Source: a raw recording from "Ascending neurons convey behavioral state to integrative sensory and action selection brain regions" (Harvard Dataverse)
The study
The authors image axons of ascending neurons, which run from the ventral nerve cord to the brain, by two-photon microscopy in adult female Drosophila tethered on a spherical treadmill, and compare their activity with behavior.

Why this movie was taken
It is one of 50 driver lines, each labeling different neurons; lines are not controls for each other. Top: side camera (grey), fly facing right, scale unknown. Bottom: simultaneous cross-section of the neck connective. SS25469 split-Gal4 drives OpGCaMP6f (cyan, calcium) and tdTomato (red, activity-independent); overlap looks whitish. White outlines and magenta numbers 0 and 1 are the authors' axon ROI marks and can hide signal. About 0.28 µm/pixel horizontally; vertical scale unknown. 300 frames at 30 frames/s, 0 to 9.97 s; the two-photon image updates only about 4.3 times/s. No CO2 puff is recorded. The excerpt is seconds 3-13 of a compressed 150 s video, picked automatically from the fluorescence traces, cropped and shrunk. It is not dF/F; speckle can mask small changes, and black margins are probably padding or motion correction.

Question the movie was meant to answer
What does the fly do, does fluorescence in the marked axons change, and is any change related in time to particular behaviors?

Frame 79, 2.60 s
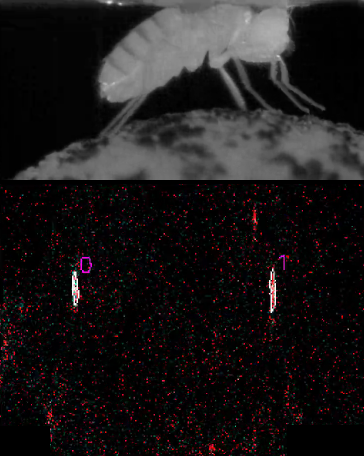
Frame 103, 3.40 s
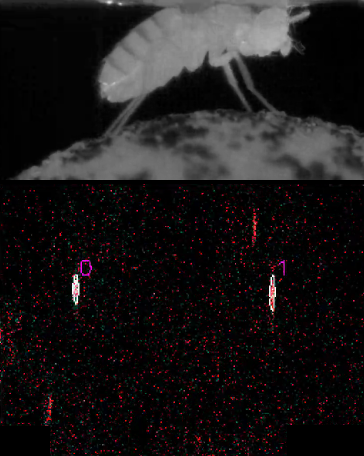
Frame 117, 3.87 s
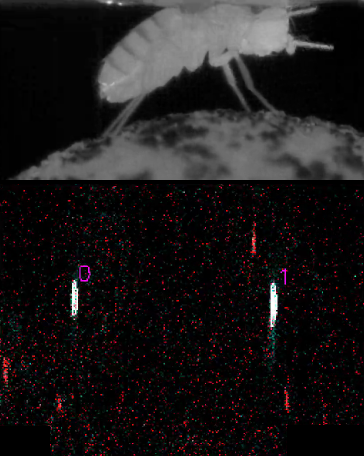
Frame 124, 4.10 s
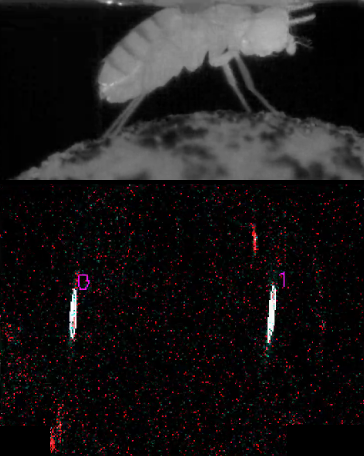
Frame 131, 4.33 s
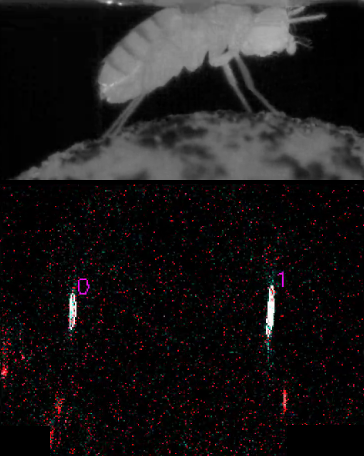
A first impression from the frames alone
Foreleg rubbing recruits the pair much less than head sweeping. Seen: axon 1 stays tdTomato-weighted and axon 0 declines during rubbing (about 2.1 to 3.27 s). Both become OpGCaMP6f-rich after head sweeping resumes by 3.40 s. Both actions move the forelegs rapidly, and the hind and middle legs brace in each. Inference: the cells are probably not reporting foreleg movement in general. Head contact, foreleg elevation, head or neck posture, or a head-sweep command could be the relevant signal. Only one clear rub-to-sweep transition is available.

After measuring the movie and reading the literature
Neck neurons active in head-wiping, quiet in leg-rubbing
In one fly and one rubbing bout, a pair of nerve fibres running to the brain was brighter in all 21 images taken while the front legs wiped the head than in all 5 taken while they rubbed each other, as the source paper already reports for this line.

Two needed tests cannot be run: a second SS25469 fly, and sweeping without head contact. The evidence is one fly and one full rubbing bout, and axon 0 alone does not pass a circular-shift test (p=0.14).

The fly wipes its head until about 1.9 s, rubs its forelegs together from about 2.05 to 3.3 s, wipes again until about 6.1 s, then mixes rubbing and stepping and stands still. Calcium averaged over the two axons was higher in 21 of 21 wiping images than in all 5 rubbing images. The same held for axon 1 in 21 of 21, but for axon 0 in only 17 of 21. Axon 1 rose within one 0.23 s update of resumed wiping.

Several results go against a clean reading. Axon 0 stayed above its resting maximum in 4 of 5 rubbing images, so only axon 1 and the pair mean were at rest level. Axon 1 had already fallen by 0.87 s during continued wiping. In the mixed period, without head wiping, axon 0 reached 210 and one of seven pair images lay in the wiping range. The reference dye was slightly higher in wiping (210 against 202), and after regressing out dye and vertical position the direction remained but the ranges overlapped.

Could the processing have made it? The panel is a saturated, compressed rendering, the outlines change size, and the window was picked automatically for fluorescence changes. A measure of fixed size still separated wiping from rubbing, and just outside axon 1's outline calcium fell in rubbing while the reference did not. An artefact is unlikely to be the whole cause, but peak sizes are not calibrated, and the excerpt selection favours large changes.

The source paper already reports this. It calls this line's pair 'eye groom' neurons, active only during eye grooming and sometimes asynchronously, and the caption of Fig. 6h names the same comparison with rubbing; I could not see the plot. A related study found descending neurons that encode head grooming rather than leg rubbing. Nothing in the main claim is new. None of the four other movies opened is this line, so repetition is untested.

The cause is untested. The authors suggest a leg-joint movement peculiar to eye grooming; head contact, posture or a command remain possible. That the two axons swap according to the side being wiped is only a lead.

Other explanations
1. Focus, neck motion or outline-size artefact, about 5%: fixed-core measure and G-specific halo speak against; slightly higher R in sweeping, saturation and overlapping residuals speak for a partial contribution.
2. As the drive, not exclusive of the main explanation: a joint feature of sweeping (coxa-trochanter roll), proposed by the authors, about 45%; a simple symmetric version is disfavoured because axon 1 is low for about 1.1 s of sweeping.
3. As the drive: head contact, head posture or side wiped, about 30%. Head posture differs between bouts; side cannot be scored.
4. As the drive: efferent grooming command, about 25%; lead or lag not resolvable at 0.23 s.
5. General foreleg movement: disfavoured for axon 1 and the pair; motion near the head was 5.0-8.1 in rubbing and 2.5-7.2 in sweeping. Not excluded for axon 0, given the mixed period.
6. Decay from earlier sweeping: can explain why axon 0 is above rest in rubbing.

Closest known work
PMC10076225 (opened, source; nearest): same line, same rubbing-versus-eye-grooming contrast and conclusion. Left as new: nothing for the main claim.
PMC9605690 (opened): descending neurons predominantly encode head grooming rather than front leg rubbing; same contrast, opposite pathway direction; also warns of slow indicator decay across sequential sweep and rub.
PMC6197219 (opened): nerve cord imaging in grooming; no passage matched my terms.
PMC8694699 (abstract only): sweep/rub bouts alternate at 0.3-0.6 Hz; behaviour only.

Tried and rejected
Drift, defocus or outline size as the whole cause (fixed core, halo). General foreleg movement as the cause for the pair. My own earlier statement that rubbing equals rest: true for axon 1 and the pair mean, withdrawn for axon 0 (4/5 rub images above rest maximum). Other lines as controls (different neurons). Scoring which eye is wiped, and lead or lag of calcium: not possible from this view and update rate.

